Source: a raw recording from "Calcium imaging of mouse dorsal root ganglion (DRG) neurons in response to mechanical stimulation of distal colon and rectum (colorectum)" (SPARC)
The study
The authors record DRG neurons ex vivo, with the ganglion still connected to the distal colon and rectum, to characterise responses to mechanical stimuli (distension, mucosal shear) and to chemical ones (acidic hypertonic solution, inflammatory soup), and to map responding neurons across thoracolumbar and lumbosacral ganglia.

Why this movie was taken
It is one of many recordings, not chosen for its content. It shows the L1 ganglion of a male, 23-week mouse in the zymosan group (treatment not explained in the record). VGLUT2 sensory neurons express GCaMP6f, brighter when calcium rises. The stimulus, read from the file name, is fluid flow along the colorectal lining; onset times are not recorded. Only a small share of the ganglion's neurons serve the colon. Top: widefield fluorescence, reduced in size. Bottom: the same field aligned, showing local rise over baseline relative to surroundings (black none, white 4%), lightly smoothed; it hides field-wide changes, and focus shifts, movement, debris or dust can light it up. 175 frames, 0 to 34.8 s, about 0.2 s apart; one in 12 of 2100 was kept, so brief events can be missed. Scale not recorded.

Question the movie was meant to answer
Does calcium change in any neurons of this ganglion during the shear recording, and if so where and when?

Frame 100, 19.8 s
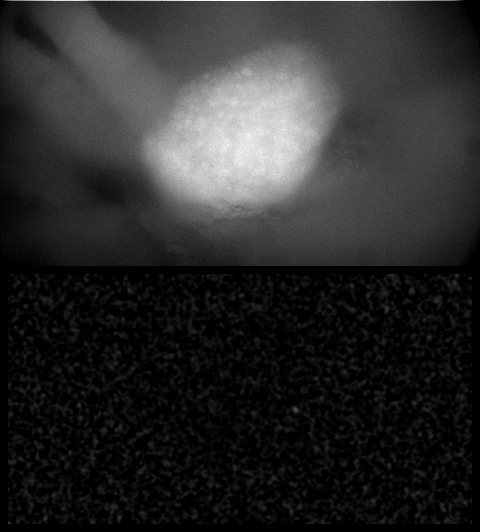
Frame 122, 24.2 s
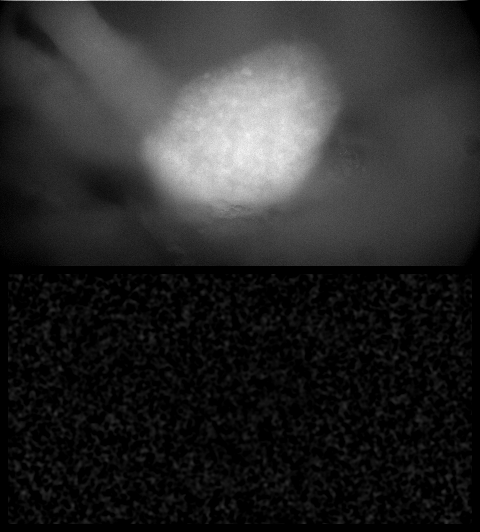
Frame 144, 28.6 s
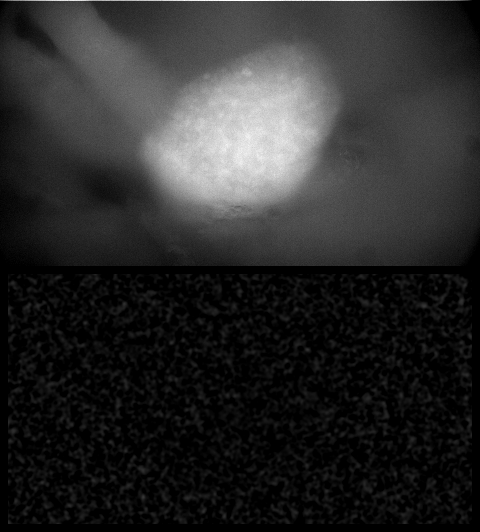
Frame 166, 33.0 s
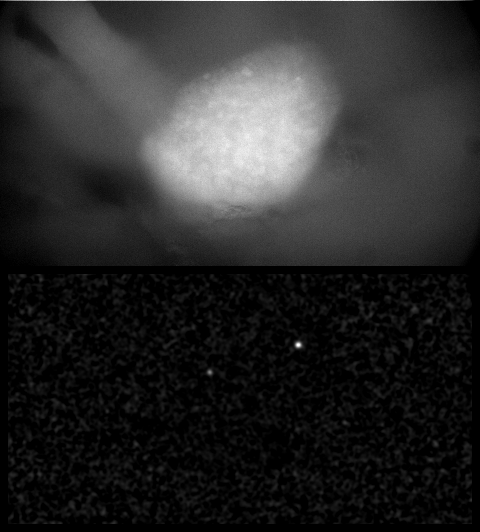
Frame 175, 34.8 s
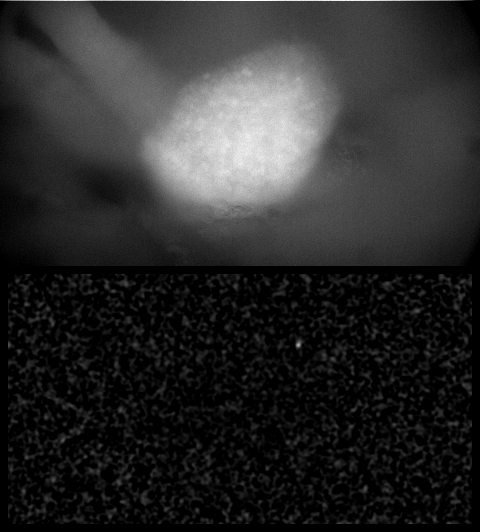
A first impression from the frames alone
Two distant somata start their largest calcium rises almost together and climb in similar steps. Seen: both spots appear near 30.2-30.6 s. Each reaches a first step near 31.4-31.6 s, dips, then reaches about 7-7.5% near 32.4-32.8 s, while other somata stay at background and the ganglion does not move. The far-half cell also becomes a bright point in the raw image, so this is not a product of the contrast processing. Known: primary sensory neurons have few direct synapses in the ganglion, so near-synchrony between distant somata suggests shared peripheral input or some other coupling. Inference: both may serve the same patch of colon and have been reached by shear (onset or offset) near 30 s. Against this, both fired earlier without such coincidence, so two intermittently active cells may simply have coincided.

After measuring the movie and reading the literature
Two nerve cells flared together, possibly by coincidence
Two well-separated nerve cells in one mouse sensory ganglion began their largest calcium rises of a recording within about half a second of each other, but this large joint rise did not recur in four other recordings where both could be followed, so coincidence is the simplest reading although a shared signal from the colon is not excluded.

The test that would decide this, repeated shear of known timing with both cells in focus, cannot be run here: valve times are absent, and in the only other shear movie one cell is not resolved.

The event is real, and there is one of it. Two compact spots 93 px apart in an L1 ganglion rise by 8-9% over their surroundings late in the recording; control sites never step by more than 0.6%. The rise is present in single frames without alignment or smoothing, so processing did not produce it. Rises begin at 30.4 s in the edge cell and 30.6-30.8 s in the far cell. The steps are only loosely alike: edge leads by 0.2-0.6 s and has ended by 33.8 s while far is still at 9%. A third cell fired just before, at 29.4 s.

Sensory somata have few direct synapses in the ganglion (established knowledge), so a true pairing would suggest shared input. The counts do not settle this. Across five recordings of this layer, 1 of 7 large far bursts and 1 of 2 large edge bursts coincide. A large joint rise recurs in 0 of 4 distension recordings; weaker overlaps occur in 2 of 4. Pooled correlation is -0.09, and the same test would have found a steady link of 20% amplitude, though not reliably 10%. Uncorrected, the overlap in the main movie looks unusual (0.6% of shifts); corrected for picking this pair, P is 0.12-0.47. Onset coincidences give P=0.06-0.10 before that correction.

Against simple spontaneous firing, 5 of 6 large far bursts under distension begin inside or at the end of a pressure step (3.4 expected, P=0.15), and edge is active in or at the end of the first step in 3 of 4 runs. Both cells may serve the colon. In the shear movie the tissue shifts slightly near 5.5 and 27.5 s. If these mark flow on and off, which is inference, the pair fired about 3 s after flow ended. Far is also late-active in the other shear movie.

The nearest opened paper, PMC7991386, uses this preparation and classifies single cells; no paired timing was found in its text. Reported clustered firing concerns adjacent neurons after nerve injury. What is new is one joint rise of one distant pair.

I conclude: observation confirmed; chance overlap of two irregularly bursting cells about 60%, shared peripheral drive about 30%. Cause and mechanism are untested, and nothing here extends beyond this pair, ganglion and mouse.

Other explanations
(1) Common peripheral drive, for example colon movement or emptying after flow-off: about 30%. For: the 5.5 and 27.5 s shifts may bracket flow (inference; valve times absent), putting the event 2.5-3 s after it; far is late-active in the Lyr2 shear movie; right, edge and far fired in succession at 29.4-30.8 s; weak overlaps in 2 of 4 distension movies; possible distension responsiveness of both. Against: no tissue movement at 30 s, no consistent large joint response to distension (0 of 4), edge cannot be followed in Lyr2. (2) Response to shear onset at 30 s: about 4%; no motion step there. (3) Coupling inside the ganglion: about 4%; 93 px apart, edge leads 0.2-0.6 s, 6 of 7 large far bursts occur without a large edge burst. (4) Artefact: about 2%. Alignment, smoothing and the contrast panel did not create it (present in unaligned, unsmoothed frames); compact fixed spots and quiet control sites argue against focus or dust.

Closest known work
Nearest: PMC7991386 (opened): same preparation, stimuli and indicator; classifies single cells, no pairwise timing found. PMC6513768 (opened at passages): same method, lumbosacral ganglia; mucosal, low-threshold and muscular-mucosal somata widespread in L6, so distant cells can share a stimulus class; no pairwise timing found. What is left as new: one near-simultaneous rise of one distant pair in an L1 ganglion, no mechanism. PMC12140901 (opened at passages): clustered firing of adjacent neurons after nerve injury, clusters of about 10-21 cells; differs in distance, number and injury. PMC11017743 (opened at passages): spontaneous calcium activity in inflamed mice, the kind of firing inferred here. PMC5017920 (coupled activation of primary sensory neurons): not in the open collection, title only. PMC9916822 (abstract only): neuron-satellite glia dye coupling.

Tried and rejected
Artefact: motion, saturation, repeated frames, alignment, smoothing. Common input: onset coincidence at two thresholds, lagged and zero-lag correlation, pooled correlation with injected links as positive control, correction for pair choice. Edge-right coincidence was P=0.005-0.008 at a low threshold, but 0.25 to 1.0 at a slightly higher one and 0.19 in the continuous test: unresolved rather than disproved, not claimed. Pairs coinciding in the main movie: 4 of 21, mean 2.0 under shifts, P=0.12. My earlier statement that far bursts do not follow pressure steps was too strong (5 of 6 at or inside steps) and is withdrawn. First cross-movie alignment replaced; raw far trace in 1_2d may carry 2-8 px motion, but the bottom panel, aligned separately, shows the same bursts. The first step in 1_2d is extrapolated from step spacing. Not possible: all 2100 frames, valve times, a real time-stamped synchronous pair. Searches: checks.

